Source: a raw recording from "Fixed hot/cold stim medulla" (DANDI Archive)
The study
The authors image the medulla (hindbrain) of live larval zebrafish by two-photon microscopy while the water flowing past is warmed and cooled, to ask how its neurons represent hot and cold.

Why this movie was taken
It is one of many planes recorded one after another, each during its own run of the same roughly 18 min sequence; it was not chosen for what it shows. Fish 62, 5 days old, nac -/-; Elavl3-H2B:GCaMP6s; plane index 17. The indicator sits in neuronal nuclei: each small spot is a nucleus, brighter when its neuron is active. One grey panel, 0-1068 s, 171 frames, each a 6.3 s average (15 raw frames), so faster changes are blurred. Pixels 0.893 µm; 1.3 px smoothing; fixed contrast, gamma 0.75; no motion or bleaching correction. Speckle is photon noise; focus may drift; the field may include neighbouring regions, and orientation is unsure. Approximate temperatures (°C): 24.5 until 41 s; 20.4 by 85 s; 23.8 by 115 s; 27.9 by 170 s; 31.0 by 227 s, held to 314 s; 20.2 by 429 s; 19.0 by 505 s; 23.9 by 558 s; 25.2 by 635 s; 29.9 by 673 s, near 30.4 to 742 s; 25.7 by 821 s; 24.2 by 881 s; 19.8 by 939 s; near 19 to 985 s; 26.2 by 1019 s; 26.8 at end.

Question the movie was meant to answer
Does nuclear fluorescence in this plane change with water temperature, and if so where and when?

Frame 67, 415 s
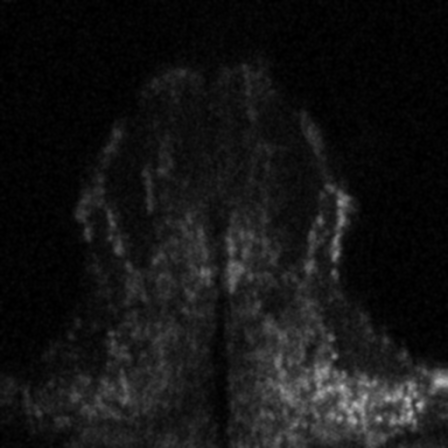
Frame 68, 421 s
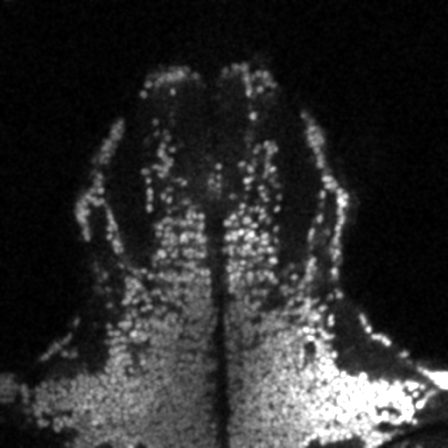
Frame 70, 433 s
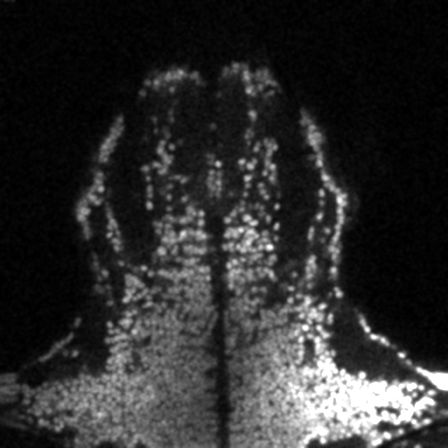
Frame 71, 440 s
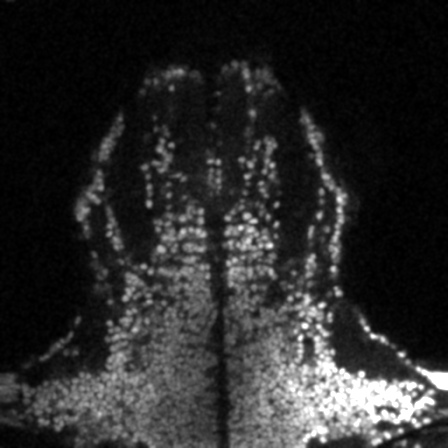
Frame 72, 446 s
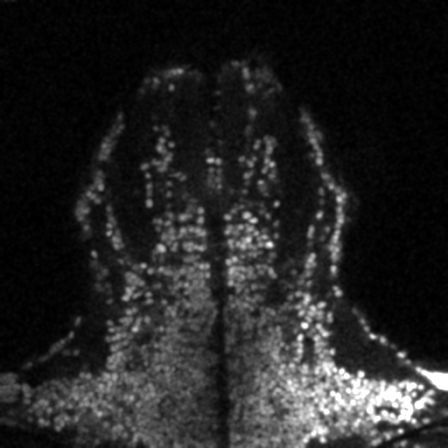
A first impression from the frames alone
One abrupt plane-wide calcium discharge in the cold, lasting tens of seconds and then self-terminating. Seen: after a smeared frame at 415 s, nuclei on both sides brighten several-fold within one 6.3 s average. They hold a plateau to about 433-440 s, fall fastest around 446-459 s and are near their earlier level by 490 s, while the water stays near 19-20 °C. The third cooling reaches a similar temperature without a discharge. Known: a brief burst should already be decaying in GCaMP6s about 12 s later. Inference: this is a seizure-like discharge or a spreading depolarization rather than cold coding. The averages hide any wavefront, because a depolarization moving at a few mm per minute could cross this field in about one bin. The background does not predict such an event.

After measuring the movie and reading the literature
Nearly all imaged hindbrain neurons brighten, then recover
In one imaged slice of a young zebrafish's hindbrain, 92% of 365 nerve-cell nuclei suddenly more than doubled in brightness for about half a minute and then faded back, and one slice of a second fish did this twice in warm water and for longer, so cold alone is not the cause; what the event is has not been tested.

What cannot be settled comes first: the mechanism. Raw 2.4 Hz frames, voltage and oxygen or heart records were not available, and the one front test in the main movie was negative (R2 0.04, chance limit 0.06).

What is seen is strong. During the second cooling in fish 62, at about 21.5 °C, 92% of 365 nuclei more than doubled within two 6.3 s averages. Tissue rose from 0.093 to 0.605 raw units, stayed near its peak for about 20 s, fell to half by 449 s and was back by 490 s. The first reader saw this correctly.

It is not optical. The background hardly moved; dim tissue rose 2.2-fold but nuclei 7-8.5-fold; the nuclear pattern stayed in register. Averaging can hide a front but cannot make such a rise. The smear at 415 s is movement along the body axis.

It repeats in 1 of 5 other movies. Fish 76 had two events, in 99% and 94% of 323 nuclei: one in the first seconds of cooling, still near 31 °C, one during a 31.9 °C hold, about 150-160 s each to half-decay. Four movies, three of them other planes of fish 62, had none. Only 1 of 16 informative coolings had an onset in the cold, so this is not cold coding.

Spreading depolarization or a generalized seizure, or one leading to the other, fits best. The long plateau in fish 76 favours depolarization; movement at onset in fish 62 favours seizure, but fish 76 shows no such smear. Fish 76 has an onset gradient of about 14-15 mm/min in both events, faster than usual for spreading depolarization, not monotonic, and its repeatability (r=0.80) could be regional indicator kinetics. The flat top may be saturation. Afterwards fish 62 was dimmer and responded less to the second warming, but plane 4, without an event, was nearly as low, and its cooling response was almost unchanged. Hypoxia or another preparation fault could be the trigger.

The nearest paper I opened is PMC12540463: KCl-induced spreading depolarization in isolated zebrafish brain. PTZ seizures in larvae are also known (PMC6424556, PMC5465210). What is left as new is a rare, reversible, near-total event in 2 of 3 fish without a stated drug at about 21-32 °C. Andreassen et al. 2022 on heated larvae could be closer but could not be opened, and the source article was not found.

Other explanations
1. Generalized seizure alone (about 35%). For: motion at onset in fish 62 (1 of 3 events); PTZ seizures in larvae involve all regions and spread anterior to posterior (PMC6424556). Against: PTZ events recur 1-2 per min, here 1 and 2 events in 18 min; no motion smear in 2 of 3 events; over 100 s plateau in fish 76.
2. Energy failure from hypoxia, heart or flow trouble, mounting or laser load (about 15% as the whole account; as the trigger of an SD it cannot be excluded and overlaps with the best explanation). For: only 2 of 6 movies; onset at different temperatures. Against: fluorescence recovers in both fish. No oxygen, heart or flow record.
3. Strong physiological struggle or startle (about 7%). For: motion in frame 67. Against: 92-99% of nuclei; no smear in fish 76; the four negative movies never exceed 34% of tissue.
4. Cold coding or cold alone as trigger (<5%). Against: 15 of 16 informative coolings without an onset in the cold; fish 76 starts in warm water.
5. Optical, detector or focus artefact (about 2%). Against: checks.

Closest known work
Nearest opened: PMC12540463, KCl-induced SD in isolated zebrafish brain, which cites Terai et al. 2021 (not opened) for zebrafish SD in vivo. Same: SD exists in zebrafish. Differs: KCl trigger, electrical recording. LEFT AS NEW: unprovoked-looking, reversible, near-total events seen by nuclear calcium in larvae at about 21-32 °C; whether they are SD is unproven.
- PMC6424556 (opened): PTZ seizures in agar-mounted larvae; transients 1-2 per min across all brain ROIs in 43 of 43 fish, large transients in 0 of 9 controls. Same: brain-wide recruitment. Differs: drug, recurrent.
- PMC5465210 (opened): PTZ, elavl3 GCaMP6s wide-field; clusters about 5 min long. Differs: drug, repeated spikes.
- PMC7035958 (opened): review; cites Hunt et al. 2012 (not opened) for hyperthermia-evoked discharges in larvae. Same: heat, no drug. Differs: electrophysiology.
- Andreassen et al. 2022, PMC9522358: tried, not in the open collection. Cited in PMC11471146 (opened) for impaired neural activity before the thermal limit, and in PMC12158752 (opened). From memory it reports brain-wide depolarization near the upper limit; unverified. Could be the true closest paper.
- PMC5579280 (opened): cold-triggered SD in locust. Differs: insect.
- PMC10445687 (opened): hyperthermic seizure followed within 1 min by SD in Scn1a-deficient mice. Same: proposed seizure-SD sequence. Differs: mutant mouse.
- PMC9035526 (opened): brainstem SD in mutant mice.

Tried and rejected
- Light, gain or laser step: rejected. Focus or layer change as the cause of the rise: rejected.
- Projection, averaging, excerpting: single planes, no projection. Averaging 15 frames blurs onset by up to 6.3 s and could hide a front, bursts or motion; it cannot create a 6-fold rise lasting several bins. The full run (2565 of 2576 raw frames) was used; fixed contrast, not rescaling, within each movie.
- Cold specificity: rejected.
- Moving front: not supported in the main movie. In fish 76 a gradient exists but is not monotonic, and repeatability (r=0.80) does not separate a front from regional kinetics.
- Frame 67 as a motion-blurred mix of 66 and 68: R2 0.80 against 0.77 unblurred, a small gain; the detail ratio is better evidence.
- Post-event depression in fish 62: mixed. For: mean F after/before 0.84 (0.98-1.10 in the four negative movies); ROIs responding to the second warming 0.18 (0.32, 0.28, 0.20, 0.46 in the negatives); third-cooling responders 0.42, unchanged from 0.44 while they grow in all four negatives (0.57-0.79). Against: fish 62 plane 4 is nearly as low without an event (0.20); trace SD in that warming 0.186 is within the negatives (0.185-0.279); end-of-run F 0.82 is close to plane 16's 0.87; the median cooling response is nearly unchanged, 1.19 then 1.16.
- Loss of ROI warming pattern (r 0.12 against 0.75 in plane 16): not specific; fish 88 without an event gives 0.17. Cooling pattern r 0.50 against 0.68 and 0.72.
- Return of temperature responses in fish 76: not testable, as the shoulder covers the third cooling.
- Detector's third onset in fish 76 (frame 144) is a threshold re-crossing on the shoulder.
- Not possible here: raw frames, other planes of fish 76, the whole dandiset.

